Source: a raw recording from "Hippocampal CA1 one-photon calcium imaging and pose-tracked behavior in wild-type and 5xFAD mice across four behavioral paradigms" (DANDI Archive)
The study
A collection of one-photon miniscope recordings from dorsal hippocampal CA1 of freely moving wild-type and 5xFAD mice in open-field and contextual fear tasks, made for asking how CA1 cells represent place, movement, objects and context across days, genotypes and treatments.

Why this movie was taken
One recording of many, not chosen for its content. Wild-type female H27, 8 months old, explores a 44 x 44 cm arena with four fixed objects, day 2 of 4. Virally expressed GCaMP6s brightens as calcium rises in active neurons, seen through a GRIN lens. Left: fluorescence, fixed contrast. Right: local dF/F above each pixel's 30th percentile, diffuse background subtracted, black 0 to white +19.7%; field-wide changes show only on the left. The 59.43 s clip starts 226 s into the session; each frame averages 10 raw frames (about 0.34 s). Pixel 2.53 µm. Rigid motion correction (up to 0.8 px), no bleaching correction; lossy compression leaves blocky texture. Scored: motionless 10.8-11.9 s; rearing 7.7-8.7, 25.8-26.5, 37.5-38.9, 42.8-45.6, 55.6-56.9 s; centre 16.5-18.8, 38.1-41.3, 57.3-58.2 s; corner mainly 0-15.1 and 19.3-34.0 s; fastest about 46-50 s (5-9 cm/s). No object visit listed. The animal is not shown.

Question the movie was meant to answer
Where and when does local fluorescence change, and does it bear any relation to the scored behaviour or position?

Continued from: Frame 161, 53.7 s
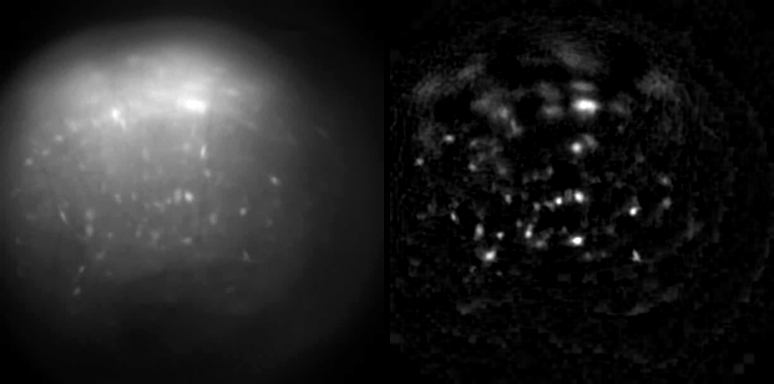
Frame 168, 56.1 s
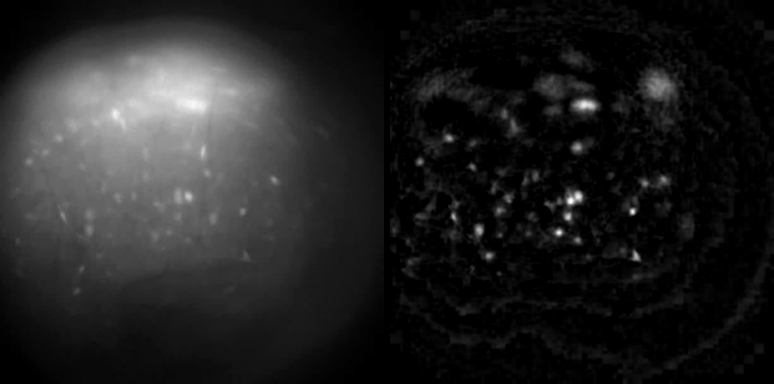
CA1 recruits cells one after another on a short path toward the band, starting before the rear at 55.6 s. The bright outer source begins to fade by 55.1 s as a compact neighbour, the site that also fired near 50.5 s, appears. Another source lights up closer to the band at 55.4 s, and a third joins the persistently active middle cell by 56.1 s. This sequence, roughly 80 µm in a second, runs opposite to the outward order seen around 43 s. It involves only three or four sources and is again faster than reported CA1 microwaves, so sequential bursts are the simpler reading; rearing cannot have started it. Two other outer sources flare at 53.7-54.1 s and dim by 55.1 s, probably brief bursts.

Beyond the band, a rounded diffuse patch strengthens from 55.4-55.7 s and keeps growing after rear onset, as a mid-band patch also rises. Blurred signals also changed near earlier rears, so a link is plausible. Tissue edges and a network of fine lines emerge faintly as well, but landmarks neither move measurably nor sharpen, so tissue shift is a weaker explanation, though a small change in depth is not excluded. The persistent band lobe changes little and raw fluorescence stays near level, arguing against a field-wide calcium rise.

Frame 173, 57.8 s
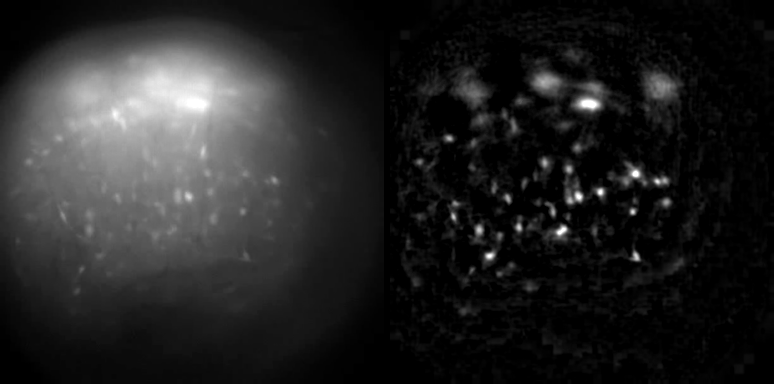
CA1 recruits scattered cells away from the band as the rear ends at 56.9 s and the mouse enters the centre at 57.3 s. A compact source far out, one of those that flared at 54 s, switches on again by 57.1 s, before centre entry. A strong flank source with faint short extensions, probably a bursting neuron with dendrites, appears by 57.4 s along with two weaker sources nearer the band. Another lights up between the flank and middle cells at 57.8 s. These separated onsets favour patchy firing over one spreading front. The flank cell's timing allows a centre response, but its onset falls within a third of a second of entry and one entry cannot show it. Of the earlier short path, only the middle source fades by 56.7 s; the outer one is still bright at 57.8 s and the one beside the persistent middle cell dims only from 57.4 s, so the path broke up unevenly rather than ending as a passing front.

The rounded patch beyond the band dips as the rear ends, then recovers fully, so it does not simply follow rearing. The mid-band patch strengthens throughout, and the persistent lobe brightens from 57.4 s, sharply at 57.8 s, with raw fluorescence, suggesting added blurred activity. A curved process brightens again, while fixed landmarks do not sharpen, so calcium in that process is at least as likely as a focus shift.

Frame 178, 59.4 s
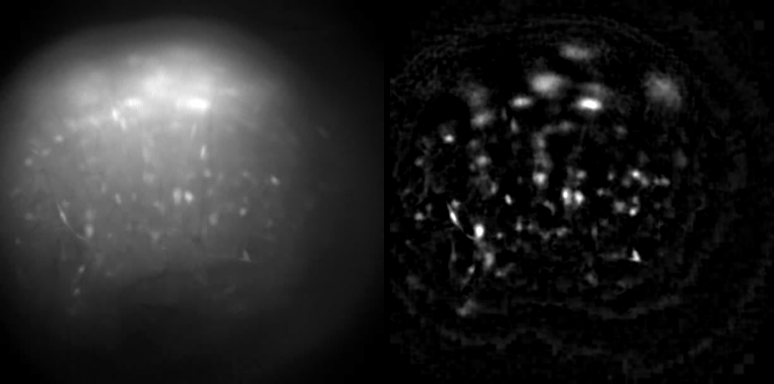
CA1 activity passes from the cells lit around centre entry to new sources as the mouse leaves the centre at 58.2 s. The flank cell gradually dims, and the source between it and the middle group fades from 58.8 s to less than half by 59.4 s, as expected after bursts. The flank cell's timing still permits a centre response but cannot distinguish it from an isolated burst. A source nearer the band peaks at 59.1 s, then a neighbour strongly joins the persistent middle cell at 59.4 s.

Along the band, two smaller sources and an outer patch strengthen by 58.8 s, while the main lobe stays bright. A diffuse hook then forms between the band and the 59.1 s source; this could be dendrites, neuropil or a local calcium spread. The long curved process brightens strongly too, without sharpening of fixed landmarks, so slow calcium in a process remains possible.

Across the clip, compact activity is local and staggered, with some clustered recruitment, and no single source clearly follows a scored behaviour or zone; too few visits exclude such tuning. The diffuse signal away from the band behaves differently. It is higher outside the corner than in it, rises at the main corner exits near 15 and 34 s, and broadly follows speed. That could be neuropil activity, out-of-focus cells or blood flow changing with movement.

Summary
In dorsal CA1, excitatory input and local inhibition let a small, changing subset of cells fire. Their spikes admit calcium, and GCaMP6s reports it with a lag. At 0.0 s the activity lay mostly in the bright band, plus one compact source away from it. Compact sources then switched on and faded over about one to several seconds, as bursts would, while blurred band signals often lasted longer, probably as mixtures of cells and neuropil. Clusters formed away from the band around 14.8-15.8 s and 41.0-44.3 s, the second in a loose outward order. One strongly active cell, probably a neuron with visible dendrites, began at about 38.3 s, rose about 85% in raw fluorescence by 38.9 s and then decayed over several seconds. Active cells turned over during fast movement (47-50 s), and a short sequence ran toward the band around 55-56 s. More sources were active late in the clip. Fixed tissue landmarks did not move or sharpen, so a field-wide focus shift is unlikely to account for that increase.

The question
Partly answered. Local fluorescence changes in blurred patches along the band and in compact sources away from it, with staggered onsets (0.0, 23.5, 40.3, 49.0 and 59.4 s). No single source is shown to follow behaviour or position: those lit near centre entry at 17.5, 38.3 and 57.4 s were different, and the second overlapped a rear. Band signals changed near several rears, sometimes beforehand and often outlasting them. The population does show a relation. Raw fluorescence away from the band is about 10% higher outside the corner than in it, rises by roughly 10-20% at the 15.1 and 34.0 s corner exits, beginning just before each, and correlates with speed (r about 0.67; still about 0.5 after removing the slow trend). It shows almost no correlation with rearing. Compact sources are also more numerous outside the corner, but that count grows through the clip, so behaviour and slow drift cannot be separated. With one minute, few zone changes and no tracked path, movement, place and arousal remain confounded.

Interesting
1. Diffuse fluorescence follows speed here and in three other recordings examined, one from the same mouse on day 3 and two from other wild-type mice (r 0.57-0.85). The number of active compact sources does not do so consistently, and in one mouse it fell with speed. Neuropil input, out-of-focus firing or movement-linked blood flow could explain it; confidence in the link is moderate to high, in its cause low. A calcium-independent reference channel would separate them.

2. Recruitment moved outward about 300 µm in 3 s (41.3-44.3 s), and about 80 µm toward the band around 55-56 s. The speeds, about 50-170 µm/s, exceed the 5-25 µm/s of calcium microwaves seen in CA1 after viral indicator expression (PMC11265795), so shared or sequential firing is more likely; confidence is low, because other moments show no consistent order. Extract cells at the full frame rate, test onset order against shuffled data, and look for repeats across sessions.

3. A curved process and an angular structure, nearly absent at 0.0 s, stand out at 23.5, 49.0 and 59.4 s. They step up at different times while fixed landmarks keep their sharpness, which argues against a shared focus shift. Slow calcium in dendrites or glia is possible, since the CAG promoter is not neuron-specific (PMC8426581); a local depth change is not excluded. A separate glial indicator or an activity-independent second label would test this.

4. Band signals often persist for seconds while compact cells turn over. This could mean sustained population firing, or simply overlapping cells and neuropil; I am moderately sure of the difference but not its cause. Source demixing and cellular-resolution imaging would test it.

